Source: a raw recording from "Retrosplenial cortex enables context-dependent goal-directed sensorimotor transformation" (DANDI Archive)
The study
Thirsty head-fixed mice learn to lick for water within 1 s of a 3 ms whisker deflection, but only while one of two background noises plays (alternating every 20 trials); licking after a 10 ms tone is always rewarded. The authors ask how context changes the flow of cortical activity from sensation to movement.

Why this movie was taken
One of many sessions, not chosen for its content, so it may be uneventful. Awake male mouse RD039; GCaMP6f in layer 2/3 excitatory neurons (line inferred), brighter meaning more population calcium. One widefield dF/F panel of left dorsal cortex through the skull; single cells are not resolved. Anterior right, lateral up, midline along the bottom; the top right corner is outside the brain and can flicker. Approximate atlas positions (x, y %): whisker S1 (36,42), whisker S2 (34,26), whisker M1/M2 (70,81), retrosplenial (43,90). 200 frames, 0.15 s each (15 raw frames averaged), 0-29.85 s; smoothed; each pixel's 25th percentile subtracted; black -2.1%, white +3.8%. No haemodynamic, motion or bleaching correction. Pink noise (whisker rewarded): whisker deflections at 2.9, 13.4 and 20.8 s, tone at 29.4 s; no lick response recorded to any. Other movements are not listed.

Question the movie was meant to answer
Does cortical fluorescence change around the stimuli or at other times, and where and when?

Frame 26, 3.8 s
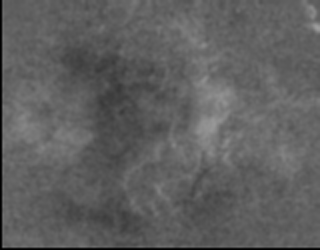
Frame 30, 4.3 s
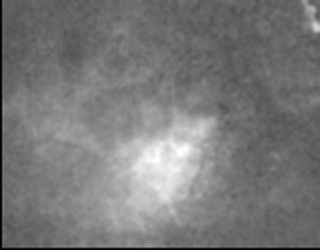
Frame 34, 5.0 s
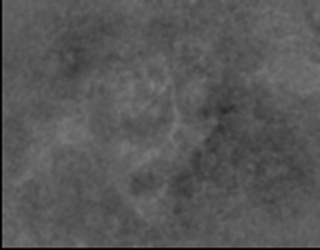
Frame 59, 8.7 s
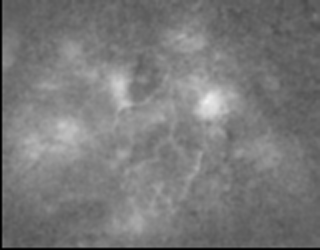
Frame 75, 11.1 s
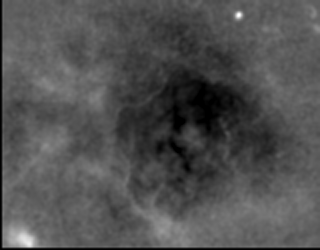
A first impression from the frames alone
Whisker S1 shows a small local rise after all three unlicked deflections, with no distinct partner in whisker S2 or M1/M2. The frames show a weak rise at the whisker S1 site at 3.0-3.2 s, a compact focus at 13.5-13.8 s and a smaller focus at 20.9 s, about 0.4-0.8% above surroundings. The earlier analysis found that about 0.4% of random triplets in this clip match. A whisker deflection is known to drive S1 through thalamus, then S2 and motor cortex. By inference, the sensory volley reached cortex on trials without a lick but did not visibly propagate. This bears on where flow is gated in the rewarded context. Spontaneous foci near S1 (17.4, 18.8, 24.1 s) and a vessel at the site limit confidence.

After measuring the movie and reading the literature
Unlicked whisker taps still activate touch cortex
When this thirsty mouse ignored three whisker taps, its main whisker touch area brightened slightly after all three and the second touch area after at least two, so the clip does not show the signal stopping in the first area.

The question is whether whisker deflections that this mouse ignored still reached cortex, and whether the signal stopped in the primary whisker area. First, what the data cannot do: there are three trials, in 0.15 s bins, without blood correction. Latency, cause and gating are therefore untested.

The first half holds. A small rise appears at wS1 after 3 of 3 deflections, strongest at 13.4 s. Raw traces alone are unconvincing against spontaneous swings (p=0.07). With the surround subtracted, wS1 beats random triplets (p=0.0025) and shifted stimulus times. It survives dropping the bin that contains the stimulus (p=0.003), but without the 13.4 s trial it is marginal (p=0.048).

The second half does not hold. The same measurement finds a wS2 rise at 2.9 and 20.8 s, each in the top 4% of the clip. At 13.4 s the answer depends on the baseline: +0.13 originally, +0.02 with the stimulus bin dropped. As a group wS2 gives p=0.0019 or 0.019 for those two windows, but 0.24 if the stimulus bin is counted as response. It is not a side-lobe of neighbouring changes (masked p=0.006). At the motor site there is no compact rise in 0 of 3, though 0.2% would usually be seen. A broad rise would escape the filter.

Across movies, both sites changed upward in 11 of 11 GCaMP whisker trials, but only 4 of 11 were individually strong at both. None of 2 no-stimulus GCaMP trials was. The single GFP trial shows nothing at wS1 and a borderline value at wS2, a weak control. wS1 without a clear wS2 occurred in 3 of 11 trials, one of them a hit in this same mouse, so the pattern does not mark misses. The hit session has similar wS2 in one window (0.20 against 0.17) but larger wS2 in another (0.23 against 0.13), so a weaker wS2 on misses is possible. The motor site hardly separates them: 1 of 3 hits and 0 of 3 misses reach the top 10%, while pooled no-lick trials have a small rise (p=0.03).

I conclude that this is the usual brief whisker response in wS1, and mostly wS2, without licking. The clip gives no support for a stop at wS1. The source paper reports early wS1 and wS2 activation in both contexts, including unlicked trials in the unrewarded one. The nearest other work, PMC8285666, already shows a diminished wS1-to-motor sequence on misses, and PMC8788860 shows wS1 cells responding on misses. Nothing new is left beyond a small example. A decisive test would average all hits and misses at 10 ms frames.

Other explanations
(a) The volley reaches S1 but not S2 on misses (first reader): about 6%. For: S2 at 13.4 s absent in the clean window; S2 mean lower than hits there (0.13 vs 0.23). Against: S2 rises in 2 of 3 misses and in both RD052 misses; one RD039 hit also has S1 without clear S2 (S2 18%).
(b) The volley reaches S1 and S2 but is weakened before whisker motor cortex on misses: about 20% as biology, untested. For: wM in top 10% in 0 of 3 misses. Against as a reading of this clip: only 1 of 3 hits in the same mouse reaches the top 10% (+0.10), hit p 0.09-0.15. Five pooled W+ no-lick trials have a small wM rise (+0.06, p=0.032), and one RD052 miss +0.19 (top 3%).
(c) Chance alignment with spontaneous foci: about 10%. For: similar foci without stimulus (frame 148); joint S1+S2 changes at 2% of times; trial 3 rides on an earlier rise; S1 without the 13.4 s trial only p=0.048. Against: shift tests, repetition across movies.
(d) Vessel, blood or movement: about 6%. For: vessel beside S1, no correction, GFP S2 +0.07 (p=0.063) and wM +0.07 (p=0.10). Against: onset within 0.15-0.3 s; compact foci; GFP S1 -0.03. One GFP trial is a weak control.
(Rival b adds to the best explanation rather than excluding it.)

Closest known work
Nearest: PMC8285666 (passages opened): wide-field imaging during whisker detection with delayed licking; in expert miss trials (Video S4, Fig S6D-E) the wS1-wS2-wM1-wM2-ALM sequence is diminished, smaller than in hits. Same: evoked response on misses. Differs: delay task, red indicator, many sessions. Left as new here: nothing beyond another small example in a context task.
PMC13313688 (source, opened in part): same mice and method; early wS1 and wS2 response in both contexts; W+ misses not isolated in the text read.
PMC8788860 (passages opened): GCaMP6f L2/3 cells in wS1 projecting to S2 or M1 respond on whisker misses, less than on hits in most windows. Same indicator and miss condition, single-cell scale.
PMC4915810 (passages opened): S2-projecting S1 neurons' responses slightly larger on hits than misses; M1-projecting not significantly different.
PMC13733777 (passages opened): wide-field target versus distractor propagation; different comparison.
PMC6972923 (abstract only): whisker input reaches S1 and S2 almost simultaneously.
PMC13346651 (abstract only): contextual gating of whisker responses by frontal cortex.

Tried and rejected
Raw ROI change: S1 p=0.074, S2 p=0.14. S1 minus ring: +0.46, +0.81, +0.24, exceeded by 6, 1, 18% of times. Peak search: only trial 2 near S1 and trial 1 near S2 reach about 5%. Filters/windows: 16 settings; median-ring measure and three stimulus-bin treatments. Filter side-lobe as the cause of S2: rejected by masking (p=0.006). My earlier statement that misses and hits match holds for the original window only: S2 is 0.13 vs 0.23 in the clean one. Blob injection: power about 0.9 for 0.3% at S2 and 0.2% at wM. Not possible here: native-frame latencies, haemodynamic correction, all-trial averages, many GFP trials.
Could processing make the effect? Baseline subtraction is a constant per pixel and cannot create a rise. Averaging 15 raw frames (0.15 s) dilutes a brief response and hides order. The excerpt holds only three trials.

